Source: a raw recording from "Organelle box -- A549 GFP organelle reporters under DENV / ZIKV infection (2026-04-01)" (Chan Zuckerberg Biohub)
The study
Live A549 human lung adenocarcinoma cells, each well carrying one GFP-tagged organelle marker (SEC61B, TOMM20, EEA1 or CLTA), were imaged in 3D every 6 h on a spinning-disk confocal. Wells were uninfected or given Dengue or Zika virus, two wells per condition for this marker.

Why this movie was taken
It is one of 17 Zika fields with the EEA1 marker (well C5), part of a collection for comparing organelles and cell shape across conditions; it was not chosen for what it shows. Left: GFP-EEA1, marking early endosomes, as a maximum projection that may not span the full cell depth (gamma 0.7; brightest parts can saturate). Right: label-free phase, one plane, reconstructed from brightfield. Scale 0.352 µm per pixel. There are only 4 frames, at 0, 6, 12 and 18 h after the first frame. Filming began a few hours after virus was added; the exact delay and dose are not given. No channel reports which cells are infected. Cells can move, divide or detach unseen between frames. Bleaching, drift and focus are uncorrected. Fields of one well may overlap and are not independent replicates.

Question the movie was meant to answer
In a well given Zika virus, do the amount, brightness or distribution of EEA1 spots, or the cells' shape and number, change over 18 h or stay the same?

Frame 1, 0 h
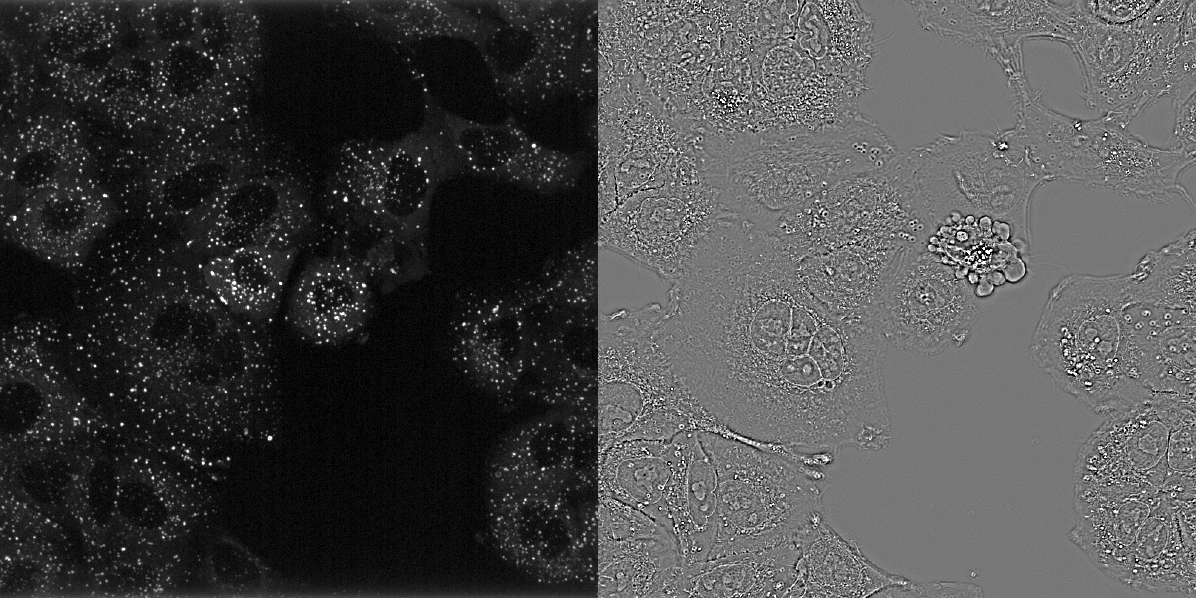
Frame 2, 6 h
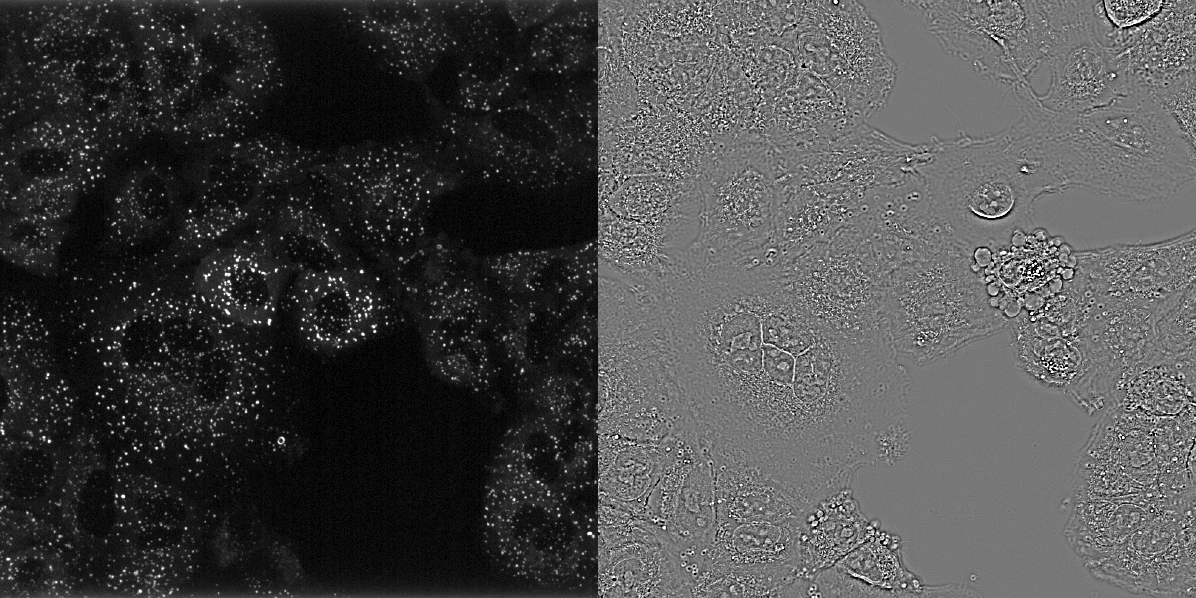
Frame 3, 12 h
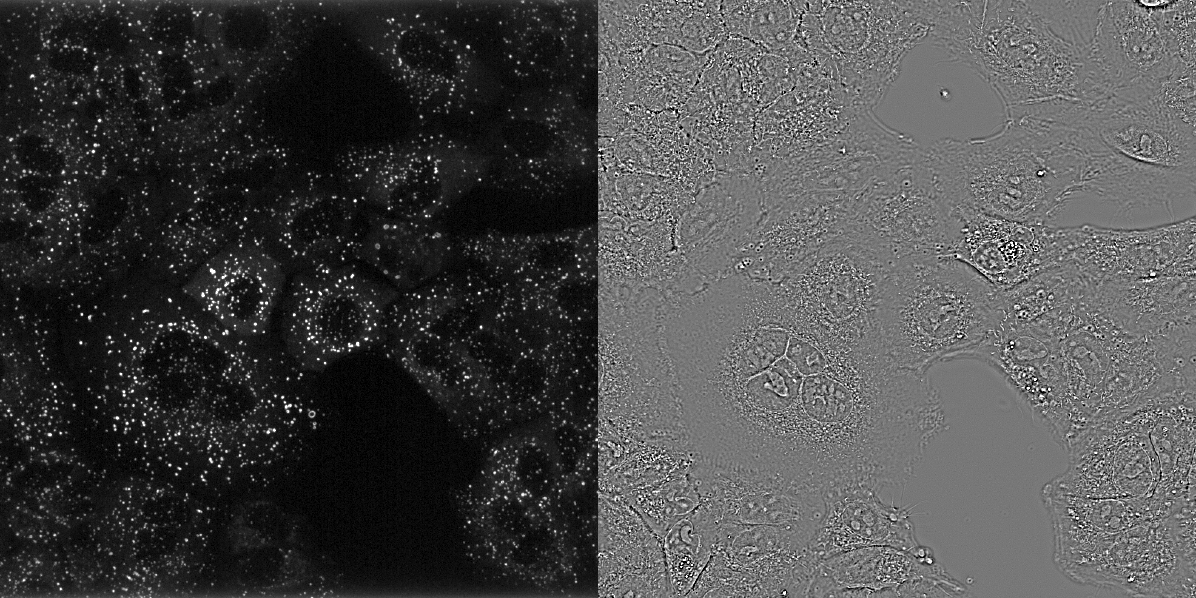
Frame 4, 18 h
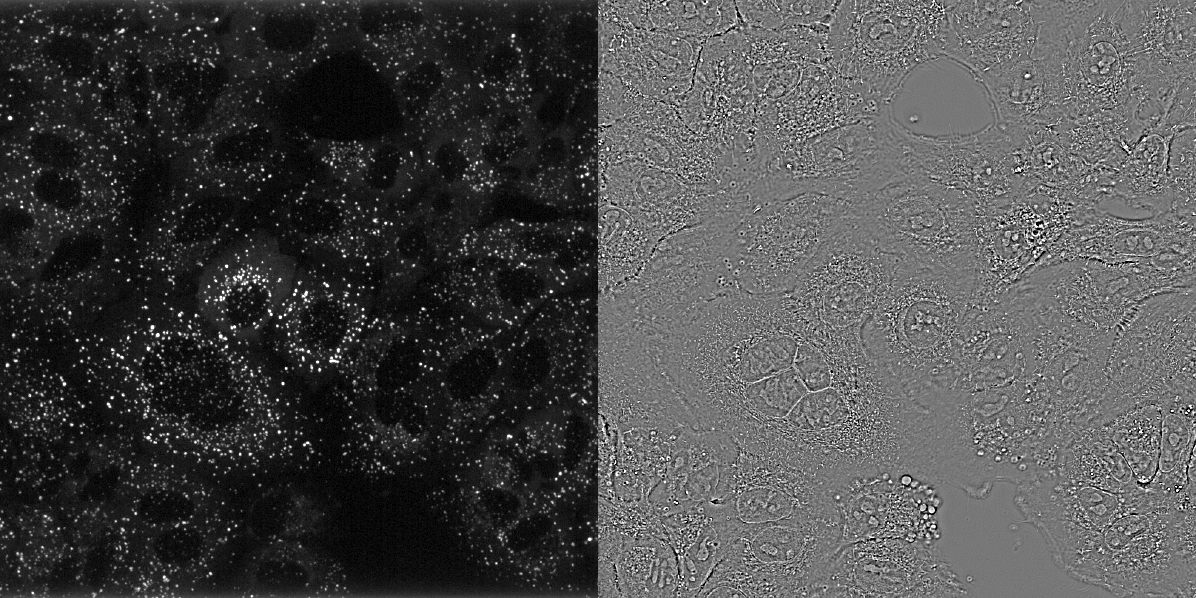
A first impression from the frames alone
One collar of bright EEA1 endosomes forms around a whole group of nuclei without the periphery emptying. Seen: EEA1 puncta are sparse and dispersed at 0 h, brighter near the nuclei at 6 h, and form a clear collar at 12 and 18 h. The collar encloses the nuclei as one unit, and few bright endosomes lie along the borders between nuclei. My earlier counts gave about a doubling within 12 µm of the nuclei with no loss at 12-18 µm. Established: early endosomes can travel on dynein toward microtubule minus ends, and in some multinucleated cells nuclear envelopes nucleate microtubules. Inference: the cell gains or brightens endosomes around a shared perinuclear microtubule array, rather than only pulling in existing ones. A cell centre thickening over time, or a Zika effect, could also contribute.

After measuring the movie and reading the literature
Endosome ring brightens around one cell's clustered nuclei
In one large cell with about four packed nuclei (1 of 5 multinucleated cells or groups looked at), bright early-endosome spots close to the nuclei rose 2.7-fold over 18 hours in a flattened image without clear loss farther out, but one-nucleus neighbours already have such rings and a change in cell height could explain part or all of it.

What cannot be tested comes first. The flattened image may miss part of the cell, nothing marks microtubules or infection, and no matched second cell was found; so the cause is open. The projection could have produced part or all of the change, if this cell flattened or rose into the sampled depth.

What is seen concerns one cell. It holds about four nuclei pressed together, with shared borders plain in phase at every time point. Its endosomes are scattered and dim near the nuclei at 0 h and form a bright ring by 12-18 h. Bright spots within 12 um of the cluster went 52, 99, 122, 140, while the 12-18 um shell held at 31, 30, 45, 38. Counting dim spots too, the gain is 1.8-fold, so brightening contributes. The ring climbed from the 37th to the 98th percentile of nuclei in six movies and survives outline error. The cell was chosen because it changed, so these figures describe it and do not test a rule.

Several measurements go against the first reading. Borders between nuclei are not avoided: bright spots there are about twice as dense as over the nuclei, and with dim spots included border density at 18 h is close to the collar's. Signal at 20-30 um dipped until 12 h before recovering. Near-nuclear spots in the two neighbours also rose about 1.36-fold, and field-wide density 1.4-1.5-fold. Spots over the nuclear cluster rose from 2 to 19 as its area grew by over a third, as a height change would give; steady focus and no such rise over the neighbours' nuclei argue only against a whole-field shift. None of four other multinucleated cells or groups, judged by eye, did the same.

The pattern itself is ordinary. Two single-nucleus neighbours carry equally strong rings from the start, rings occur in an uninfected movie, and a perinuclear EEA1 cloud is reported across cell types (PMC4930482). A shared microtubule array has precedent in osteoclasts (PMC7725499) but is untested here. Zika is unsupported: near/far ratios fluctuate alike in infected and uninfected wells.

My reading, at about 0.55, is a normal perinuclear endosome cloud that became fuller and brighter in this cell, with a height change as the main rival at about 0.3. What is left as new is one timed example. The record has no paper, and nine searches cannot show absence from print. The full z-stack, counted per cytoplasmic volume in this cell and its neighbours, would decide.

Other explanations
1) Cell-height change or sampling depth in this cell: about 0.3. For: max projection may not span the cell; nuclear area grew 36%; threshold-10 spots more than 3 um inside the cluster rose 2, 12, 13, 19. Against: focus proxy flat and A and B show no rise over their nuclei (13,7,7,13; 11,8,5,2), which argues against a whole-field shift only. 2) Dynein transport on a shared nuclear-envelope microtubule array: about 0.07. For: such arrays exist in multinucleated osteoclasts. Against: no sustained outer loss, same rings around single nuclei, borders not depleted; untested in these cells. 3) Zika effect: about 0.05. No infection channel. Population near/far ratio (threshold 10) 1.46, 1.60, 1.68, 1.24 here and 1.77, 1.43, 1.73, 1.44 in an uninfected movie. Field-wide spot density rose 1.5x in uninfected C2 too. 4) Display, bleaching or staining-level artefact: about 0.03. Fixed contrast and rising signal; median level next to the nuclei (0-3 um) rose only 4.70 to 5.62. Note that neighbours also rose: threshold-10 spots at 0-8 um, A 36 to 49 and B 39 to 53, about 1.36x each; ring value A 1.19x, B 1.46x, so some of the 2.7x is shared.

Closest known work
Nearest: PMC4930482 (opened by passages): early (EEA1), recycling and late endosomes cluster in a perinuclear cloud across cell types, retained by ER-located RNF26; Figure S1 caption lists EEA1 in several cell lines as max projections. Same: perinuclear EEA1 cloud. Left as new: only a timed build-up around one group of nuclei in a single A549 cell. PMC7725499 (opened by passages): nuclear-envelope microtubule organising centres and circumnuclear Golgi in cardiomyocytes and multinucleated osteoclasts. Same: organelle ring at nuclei. Differs: Golgi, other cell types. PMC7290758 (abstract opening only): Golgi largely encircles the nucleus in G2; not endosomes. PMC7194439 (abstract opening only): EEA1 vesicles as a pre-existing compartment; nothing on multinucleation in the text seen.

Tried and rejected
Whole-field focus drift (focus proxy flat). Outline error (ring unchanged for +/-1.4 um). Simple inward redistribution: no sustained outer loss, though a transient dip at 20-30 um by 12 h. A population-wide perinuclear shift: near/far ratios fluctuate in all six movies without a sustained rise (the automatic nucleus finder is imperfect and largely misses the giant cluster). Four other multinucleated cells or groups: by eye only, no comparable growth, some with spots between nuclei. Not quantified: those four cells. Not possible: depth, microtubule and infection tests.

